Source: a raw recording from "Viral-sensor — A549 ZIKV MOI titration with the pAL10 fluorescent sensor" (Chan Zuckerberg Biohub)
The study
Live A549 human lung adenocarcinoma cells carrying a fluorescent (GFP) Zika-virus sensor were filmed on a Dragonfly confocal. The collection has one uninfected well (03) and wells given Zika virus at MOI 5 (04), 1 (05) and 0.2 (06), with 16 fields each. From general knowledge, not the record: such sensors are anchored in the endoplasmic reticulum and move into the nucleus once the viral protease cuts them.

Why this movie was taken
It is one field of the uninfected control well, for comparison with the infected wells. Nobody chose it for what it shows. Left: pAL10 fluorescence (white), a projection that may not span the cells' whole depth, gamma 0.7, fixed contrast; the brightest parts can saturate. Right: label-free phase of the same field, one plane. 0.412 µm per pixel; 100 frames, 30 min apart, 0 to 49.5 h after the first frame. No bleaching, drift or focus correction. Fields of one well can overlap, so they are not independent replicates.

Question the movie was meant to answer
Without virus, how do the sensor's brightness and location within cells, and the cells' number, shape and behaviour, change or stay the same over about two days?

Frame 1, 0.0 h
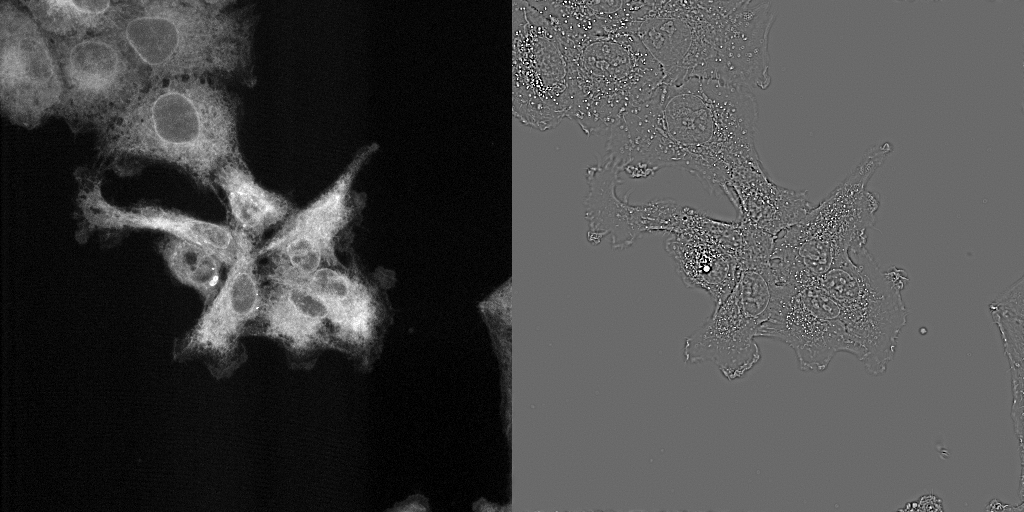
These A549 cells, an epithelial line from a human lung tumour, carry pAL10 in an uncut, ER-like distribution, as expected without virus. The reporter fills a fine cytoplasmic meshwork and outlines the nuclei with a bright rim, consistent with an ER membrane anchor because the nuclear envelope is continuous with the ER. Nuclear interiors are mostly dimmer than the surrounding cytoplasm; the signal within them may be ER above or below the nucleus in the projection, or a little free reporter. In infected cells, the Zika protease would be expected to cut the anchor and release the reporter into the nucleus, so this well tests whether the pattern stays stable through growth, crowding and division.

The cells form a loose island with open substrate around it. Larger, flatter, dimmer cells adjoin a compact, brighter group; thickness or expression level could explain the difference. Peripheral cells spread thin lamellipodia, clear in phase but faint in pAL10, probably because ER reaches actin-rich margins poorly. Two cells extend long processes, suggesting motility. One cell holds intense pAL10 spots near dense phase granules, perhaps aggregates or lysosomal material, so bright puncta alone do not indicate infection. No cell is visibly in mitosis.

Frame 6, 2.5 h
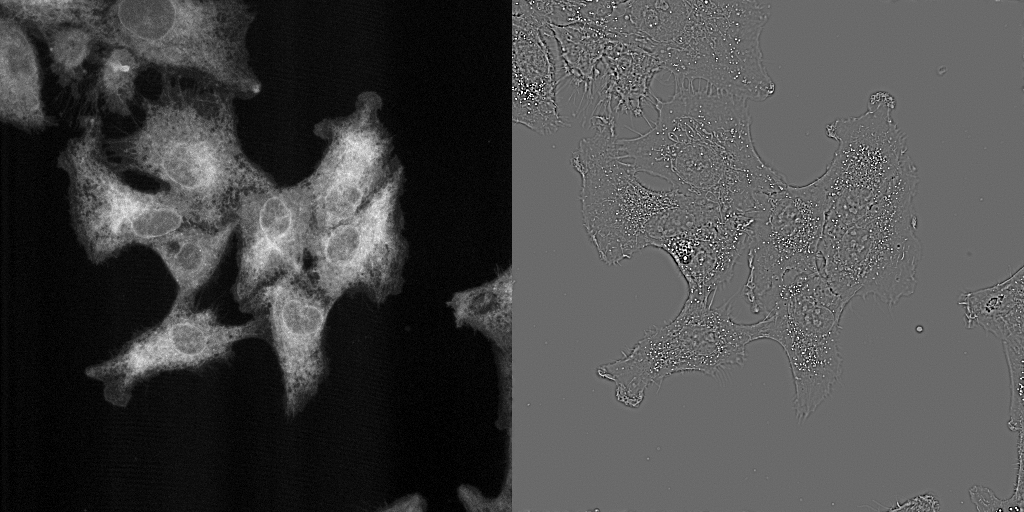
The compact group disperses by crawling while one neighbour divides. Its cells spread and pull apart, opening a gap in the centre by 1.5 h that thin strands still bridge; a neighbour then spreads partway back into it by 2.5 h. Ruffled leading edges and tapering processes suggest actin-driven protrusion pulling against remaining cell-cell contacts.

In the dimmer group, one cell rounds up by 2.0 h, leaving retraction fibres. Its nuclear rim is gone and pAL10 surrounds a dark, irregular centre, most likely condensed chromosomes excluding ER. Half an hour later two small daughters lie there, one with a bright bar, perhaps ER packed around re-forming chromatin. Mitosis thus reshapes the reporter pattern without virus.

The other cells keep the meshwork and rim. Some nuclei, including the large cell's, contrast less with their cytoplasm, but this fluctuates, fitting ER overlap or focus better than reporter release. The intense spots fade while the phase granules persist, so the spots were cleared or left the imaged depth.

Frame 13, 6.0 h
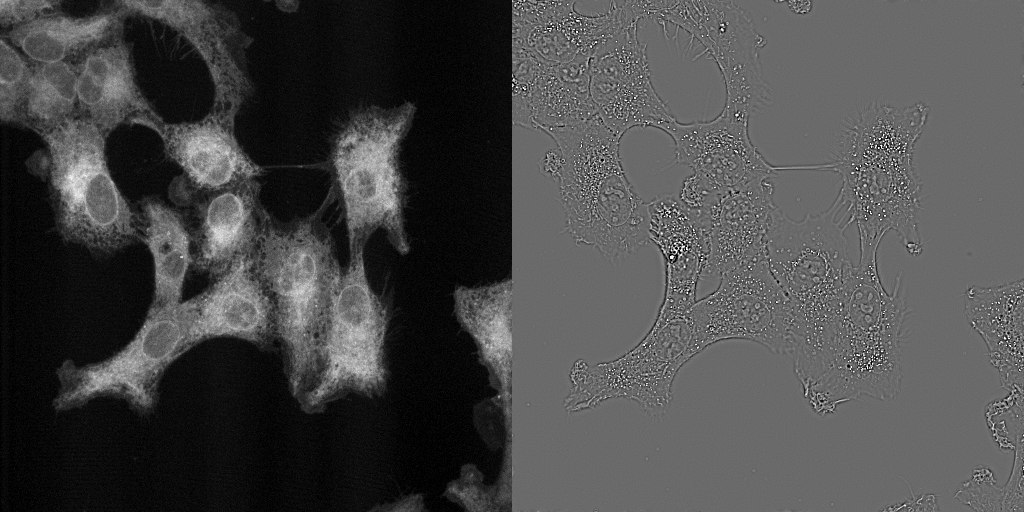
Two more cells divide, and the daughters seen in full rebuild the interphase reporter pattern within about an hour. At the left margin a cell holds bright pAL10 patches around a dark centre at 3.0 h, and two small bodies replace it by 3.5 h. A broad, dim cell is still flat with an intact nuclear rim at 4.0 h; at 4.5 h it has contracted among retraction fibres, with coarse pAL10 around a dark, irregular centre, and by 5.0 h two small daughters remain, joined by a narrow bridge. The upper one holds an intense pAL10 bar, as one daughter did after the first division. That repeat strengthens the idea of ER membrane packed against re-forming chromatin, though the chromatin itself is unlabelled. By 5.5 h the bar is gone and both have rimmed nuclei. The daughters are brighter than their flat mother, suggesting that cell thickness drives much of the brightness difference.

Rounding removes a large contact area, so neighbours are left around open gaps. The upper daughter respreads while a taut strand ties it to a neighbour, and the right-hand pair slides apart lengthwise. The first division's daughters have flattened with clear rims, one around a deeply two-lobed nucleus. No interphase cell shows sustained nuclear accumulation, as expected for uncut reporter.

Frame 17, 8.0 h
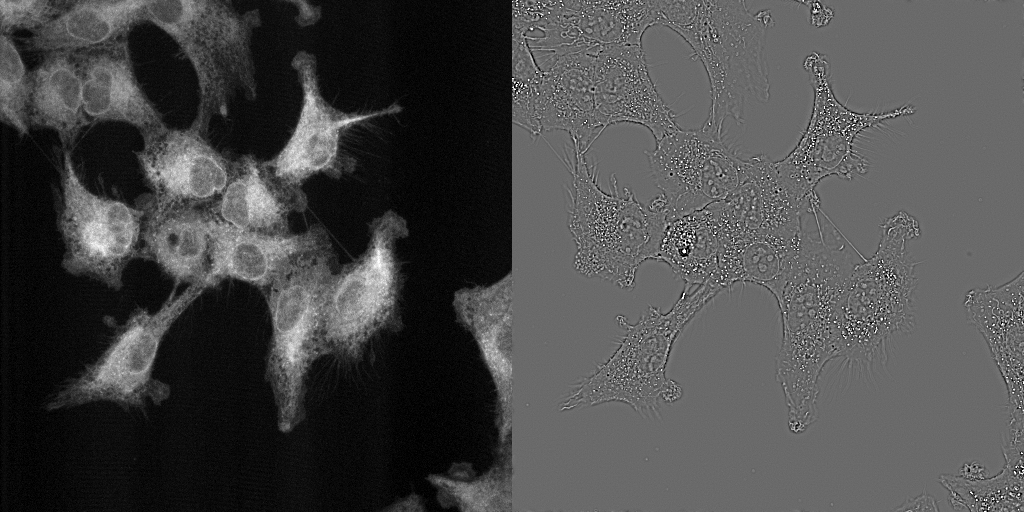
The cells keep migrating, stretching or breaking old contacts and making new ones, with no division in view. The upper right-hand cell slides away from its partner while their broad connection narrows to a long tail, then to a thin thread by 8.0 h. Its taut strand to the upper daughter is lost, yet by 7.5 h it has reached the central group by another process. As it contracts, its pAL10 brightens, again suggesting thickness rather than new reporter. The lower left cell also pulls outward, leaving a narrow neck.

In the two central cells, probably the recent daughters, the dense ER shifts to one side of the nucleus, broadly toward the side that protrudes. This suggests front–rear polarisation, though nuclear rotation could contribute.

The granule-rich cell shortens into the cluster while keeping a round, pAL10-poor void. The void lies on its cluster of phase granules, so a granule-packed vacuole or inclusion probably excludes ER there. Nuclear rims persist despite these shape changes, with no sustained nuclear accumulation.

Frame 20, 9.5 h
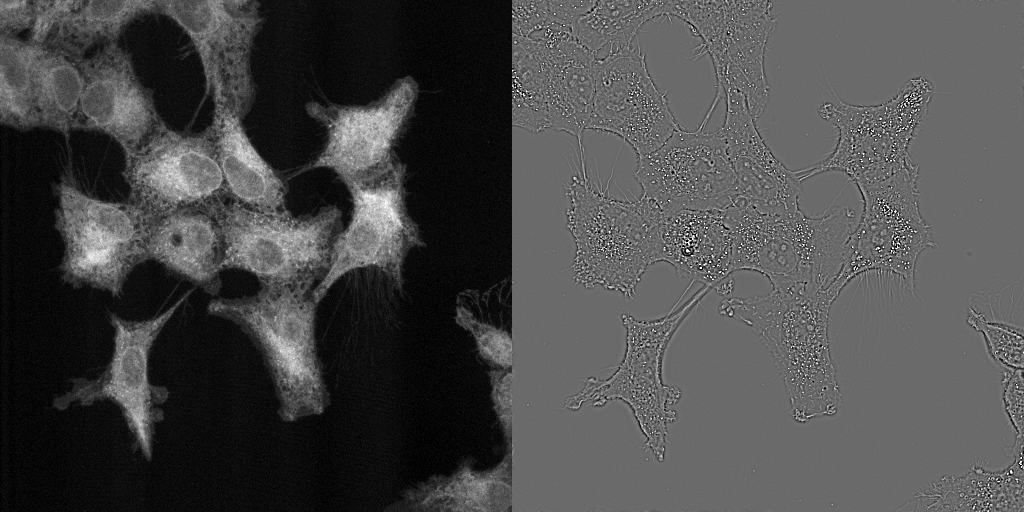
The island rearranges by crawling cells that trade contacts. The far-right cell pushes a process up to the upper right cell by 8.5 h, and its body follows by 9.5 h, leaving a narrow tail on its old partner and a fan of retraction fibres. The upper right cell spreads, then protrudes outward, and its link to the centre thins to strands. The lower cell sends a lobe, then an arm, back toward the cluster. The lower daughter moves up beside its sister and stretches to the sheet above. Dense ER faces the protrusion in this daughter and the far-right cell, but not in the lower cell, so the polarity link is loose.

A broad cell at the right edge rounds by 9.0 h and probably divides: two small bodies lie there at 9.5 h.

Faint pAL10 signal marks the retraction fibres, perhaps from reporter outside the ER. The upper right cell's nucleus, clearly rimmed at 9.0 h, is obscured by 9.5 h, more likely by overlying ER than by cleavage.

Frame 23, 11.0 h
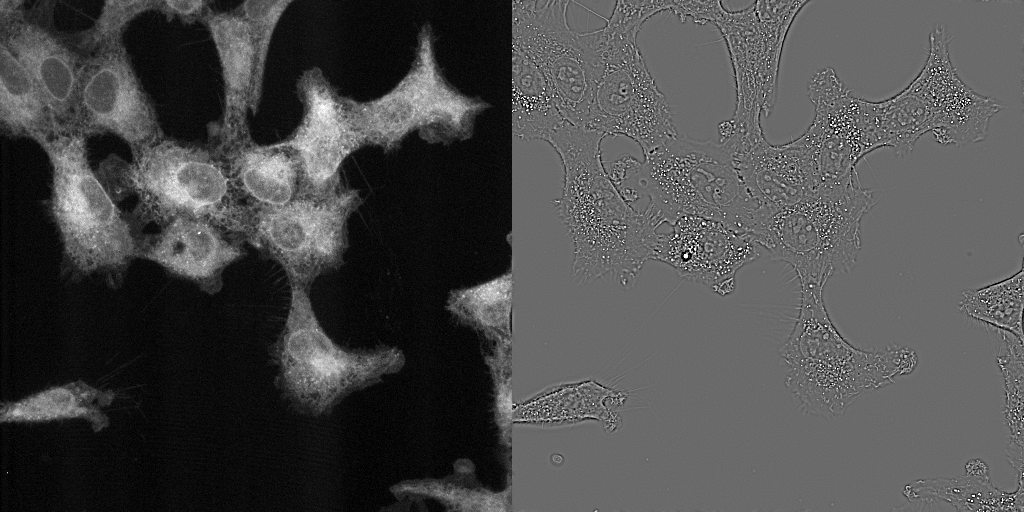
The cells pull the island apart at its margin while strengthening contacts within it, as crawling stretches each junction until it either narrows or breaks. The lower left cell turns outward and draws its tether to the granule-rich cell into a long thread by 10.5 h; by 11.0 h the thread is gone and the cell is free. The lower cell also moves outward, thinning its neck and swapping its inward arm for a new lateral one. In contrast, the left cell joins the sheet above, and the far-right cell wedges in beside the lower daughter. Dense ER leads its nucleus in the direction of travel, while the retraction fibres behind it look beaded by 10.5 h and have mostly disappeared by 11.0 h, probably by breaking or detaching.

Above the lower daughter, a cell shrinks at 10.5 h to a compact body with a nuclear outline, holding on by one straight thread among retraction fibres; by 11.0 h a cell fills that track again. This may be a simple retraction or the end of a division at the field's edge.

As the upper right cell stretches, its nucleus reappears, darker than the cytoplasm. This supports the earlier reading that overlying ER had hidden it. No cell shows sustained nuclear accumulation or a clear mitotic figure.

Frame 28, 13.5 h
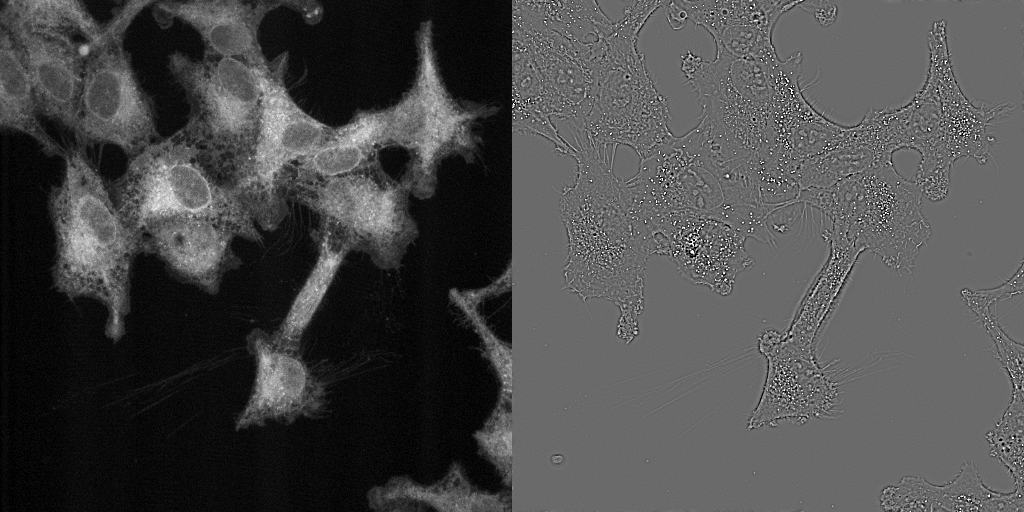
The freed lower left cell turns back and crawls quickly into the island, while the lower cell loses its tether. The lower cell's neck thins to threads by 12.0 h and remains only as fine strands through 13.0 h. The migrating cell covers about 100 µm, two to three of its own lengths, in the 2 h to 13.0 h, its broad lamella leading and long retraction fibres marking its path. By 13.5 h it spans the gap as a straight column, reconnecting the lower cell to the cluster. It probably gripped both neighbours and was stretched by their traction; whether the old strands guided it is uncertain.

The column is filled with pAL10 and its nucleus cannot be picked out. In so narrow and probably thick a cell, overlying ER explains this better than cleavage, especially since neighbours keep rimmed, darker nuclei.

The elongated upper cell advances into the cluster, pushing between the two daughters, and the lower daughter's nucleus flattens sideways, probably from crowding or stretch. No division is visible.

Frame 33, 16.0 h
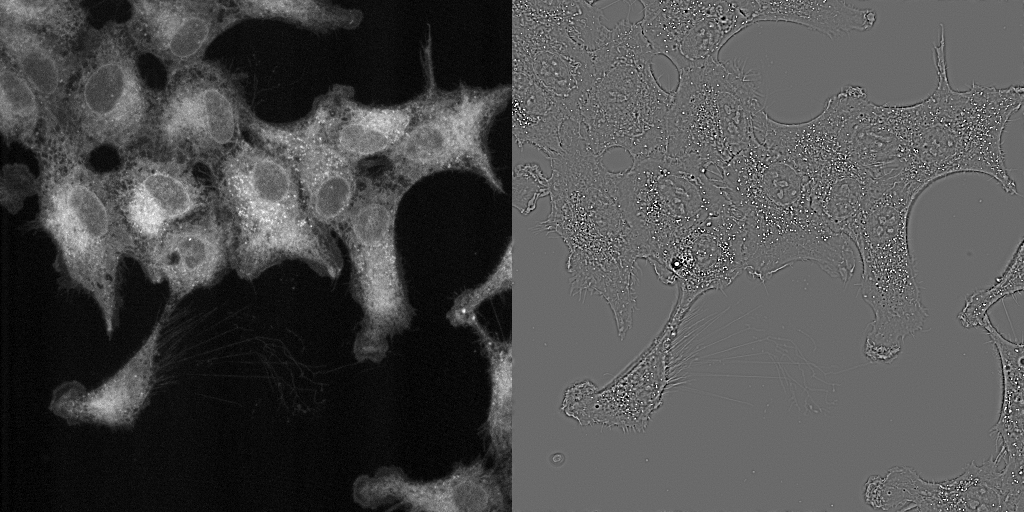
The column cell contracts back into the cluster, and the lower cell is drawn up with it before breaking away along a new route. By 14.0 h the column has become a compact body with a visible nucleus, and a short neck still holds the lower cell. Its own contractility probably helped reel that cell in, though the lower cell may also have crawled. By 16.0 h the column cell sits in the sheet with a rimmed, darker nucleus, supporting overlying ER, not cleavage, as the reason it was hidden.

The lower cell protrudes sideways, loses this link by 15.0 h and joins the granule-rich cell, then crawls outward, drawing the new contact into a thread. Its fan of retraction fibres records the detour. The cell beside the column elongates outward with dense ER ahead of its nucleus.

Small pAL10 spots become prominent in the former far-right cell, now drawn out down into the cluster, perhaps vesicles or aggregates; its nucleus stays dim, so this is not nuclear release. No division is visible.

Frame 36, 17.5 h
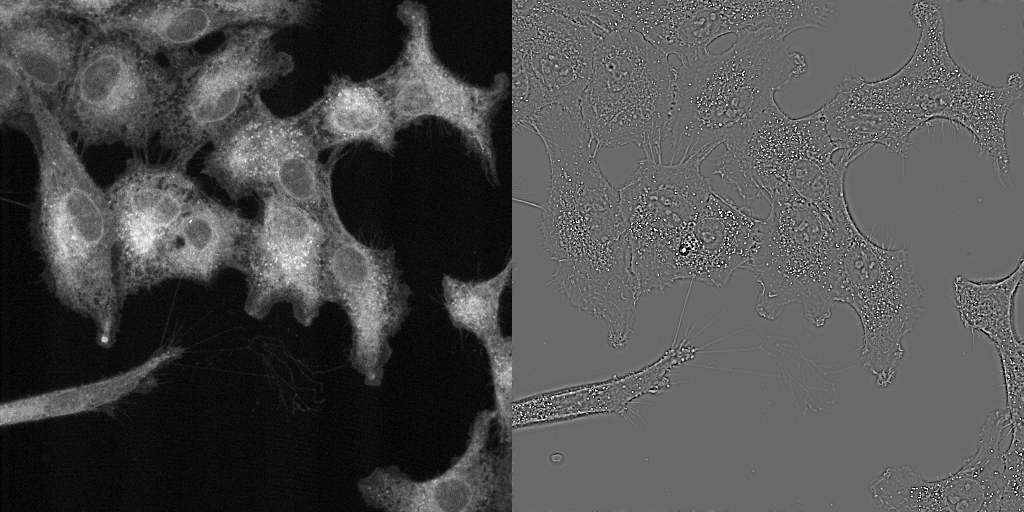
The island loosens as several cells pull outward at once, stretching their junctions into strands. The lower cell elongates into a spindle and heads out of view, its tether to the granule-rich cell drawn to a fine thread that still spans the gap at 17.5 h. The outward-moving cell beside the column pulls away from the upper right pair: a small gap at 16.5 h is crossed only by thin strands at 17.0 h, and by 17.5 h the cell holds the cluster through a narrow, curved band, a shape expected of an edge under tension. Similar strands bridge a gap opening below the upper sheet.

The compact cell of that pair withdraws its knob-like protrusion and contracts by 17.5 h, brightening around its nucleus, probably because it thickens. Its partner's nucleus is hidden at 17.0 h but faintly rimmed again at 17.5 h, too brief a change to suggest cleavage. Small pAL10 spots are now conspicuous in several neighbouring cells whose nuclei show no accumulation, so they too arise without virus. No division is visible.

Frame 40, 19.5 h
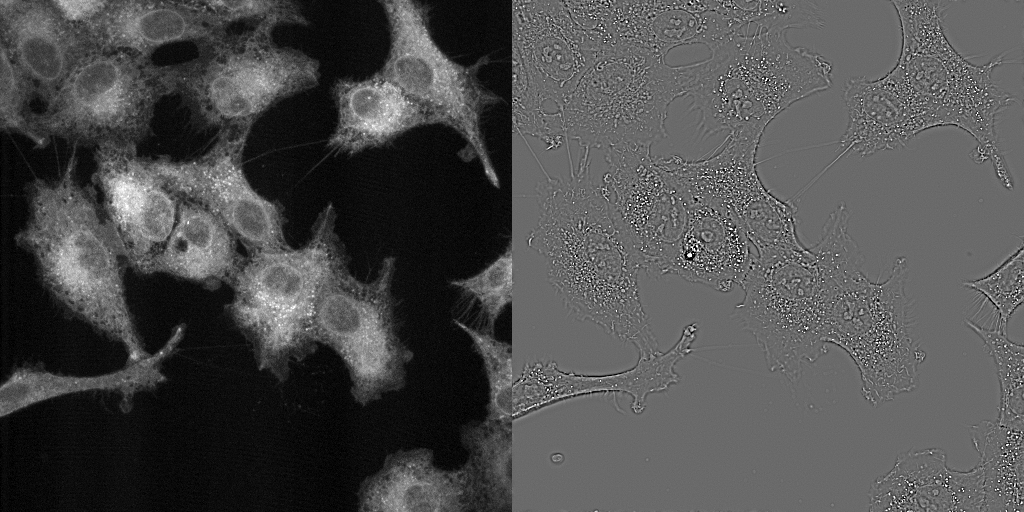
The island splits into smaller groups as outward-pulling cells break their remaining junctions. The upper right pair's broad contact with the former column cell, now also spotted, opens into a net of strands by 18.0 h, then narrows to a few tethers by 18.5 h. By 19.5 h only a faint filament still spans the gap, probably drawn-out membrane at old adhesion sites. The curved band from the lower right cell also gives way. That cell leaves retraction fibres by 18.0 h, and by 19.5 h new pointed protrusions extend back into the open space.

The left cell pulls its upper arm off the sheet, leaving thin fibres, and by 19.5 h its lower tip meets the spindle cell. That cell has lost its tether to the cluster but, instead of leaving, stays within reach. The spotted former column cell becomes the main bridge to the sheet above.

The compact cell's nucleus, partly obscured at 18.5 h, is dark and rimmed by 19.5 h, with dense ER to one side. This again favours ER overlap over cleavage. Cytoplasmic spots persist; no division is visible.

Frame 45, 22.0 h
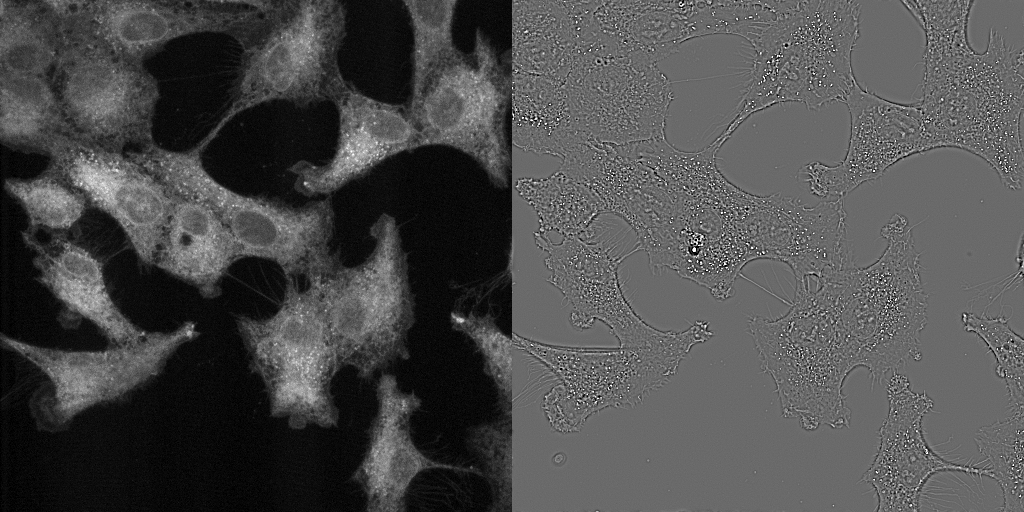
The left cell divides while still attached to the spindle cell, and its daughters rebuild the interphase pAL10 pattern within an hour. It is flat with a rimmed nucleus at 20.5 h. By 21.0 h it has contracted into an elongated body ringed by retraction fibres, with coarse pAL10 clumps around a dark, irregular centre, probably reorganised ER excluded from condensed chromosomes. Two daughters have separated by 21.5 h, and the lower one clearly has a rimmed nucleus by 22.0 h. The bright bar of earlier divisions is not seen, perhaps missed between frames. Rounding is incomplete: a thin tail keeps its hold, and the lower daughter thickens along it, probably using retained adhesions as a respreading track.

Elsewhere, the granular cell of the upper sheet crawls outward and joins the compact cell by 22.0 h, reconnecting the isolated pair, while its neck to the spotted cell thins to a strand. Fibres span the widening gap between the granule-rich cell and the lower right pair. Nuclei show no sustained reporter accumulation.

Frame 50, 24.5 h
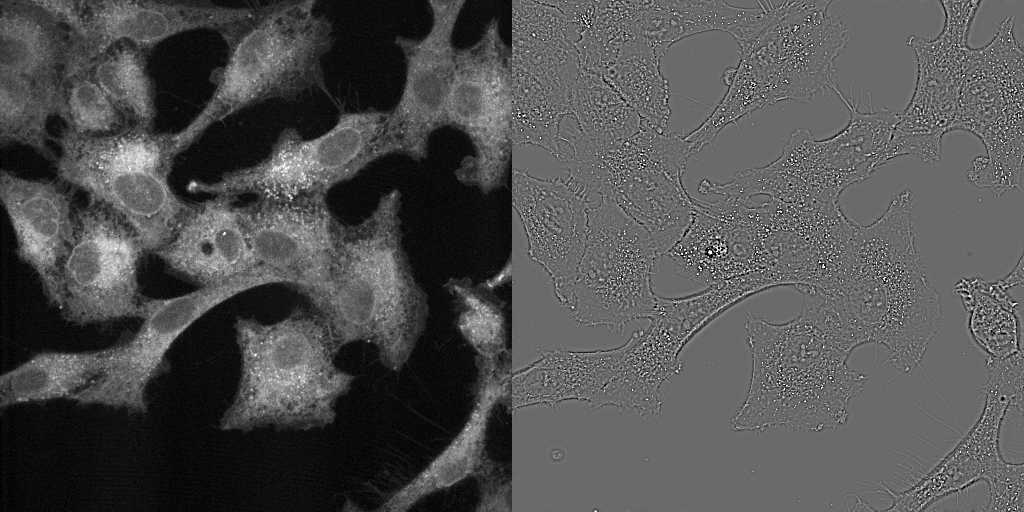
A cell in the upper sheet divides, while the spindle cell becomes a new bridge across the loosened island. The dividing cell shows a pAL10 ring around a dark, irregular centre at 23.5 h, fitting ER excluded from condensed chromosomes. By 24.0 h two small bodies lie there, and both have rimmed nuclei at 24.5 h. The left cell's daughters respread with lobed or creased nuclear rims, perhaps from uneven envelope reassembly or folding of a slack envelope.

The spindle cell releases its long rear process by 22.5 h, leaving retraction fibres. Its front reaches the granule-rich cell by 23.5 h and stretches into an arch along the lower right pair by 24.5 h; its smooth concave edge suggests tension. A cell entering from the left joins its rear. The granular cell's tether breaks, then it regrows toward the sheet.

A right-edge cell is compact from 22.5 h and fully round at 23.5 h, then pushes out a ruffled lamella by 24.0 h without visible daughters, so temporary loss of adhesion is as plausible as mitosis. Nuclear pAL10 does not accumulate.

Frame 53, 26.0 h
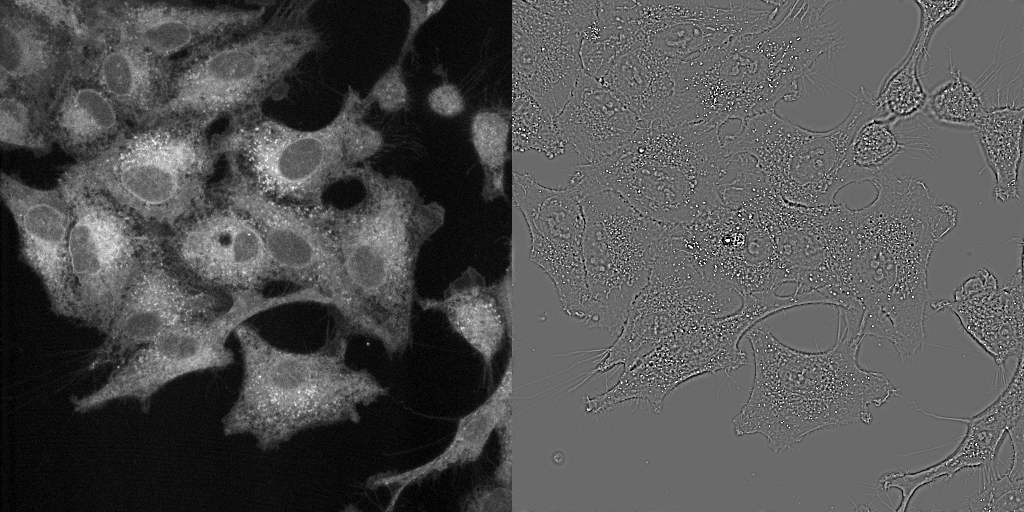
The island closes its inner gaps while cells at its upper right margin let go, at least one probably to divide. The spot-rich cell swaps its thin, knobbed tail for a broad lamella by 25.0 h, and it and the sheet opposite spread until only small slits remain. The cell that entered from the left crawls up past the spindle cell into the space beneath the left daughters, trailing retraction fibres, while the spindle's arch thins to a band with strands stretched below it.

The upper right pair is flat at 25.0 h. By 25.5 h one is a sphere among retraction fibres, most likely mitotic, and the other has narrowed onto a tail. Several small bodies lie there at 26.0 h, but half-hour sampling cannot assign parents, and much of their height may lie outside the imaged depth.

The upper sheet's daughters have larger, well-rimmed nuclei, and one left daughter's creased rim has smoothed, favouring a slack envelope filling out. Interphase nuclei stay dimmer than surrounding ER, even beside abundant cytoplasmic spots.

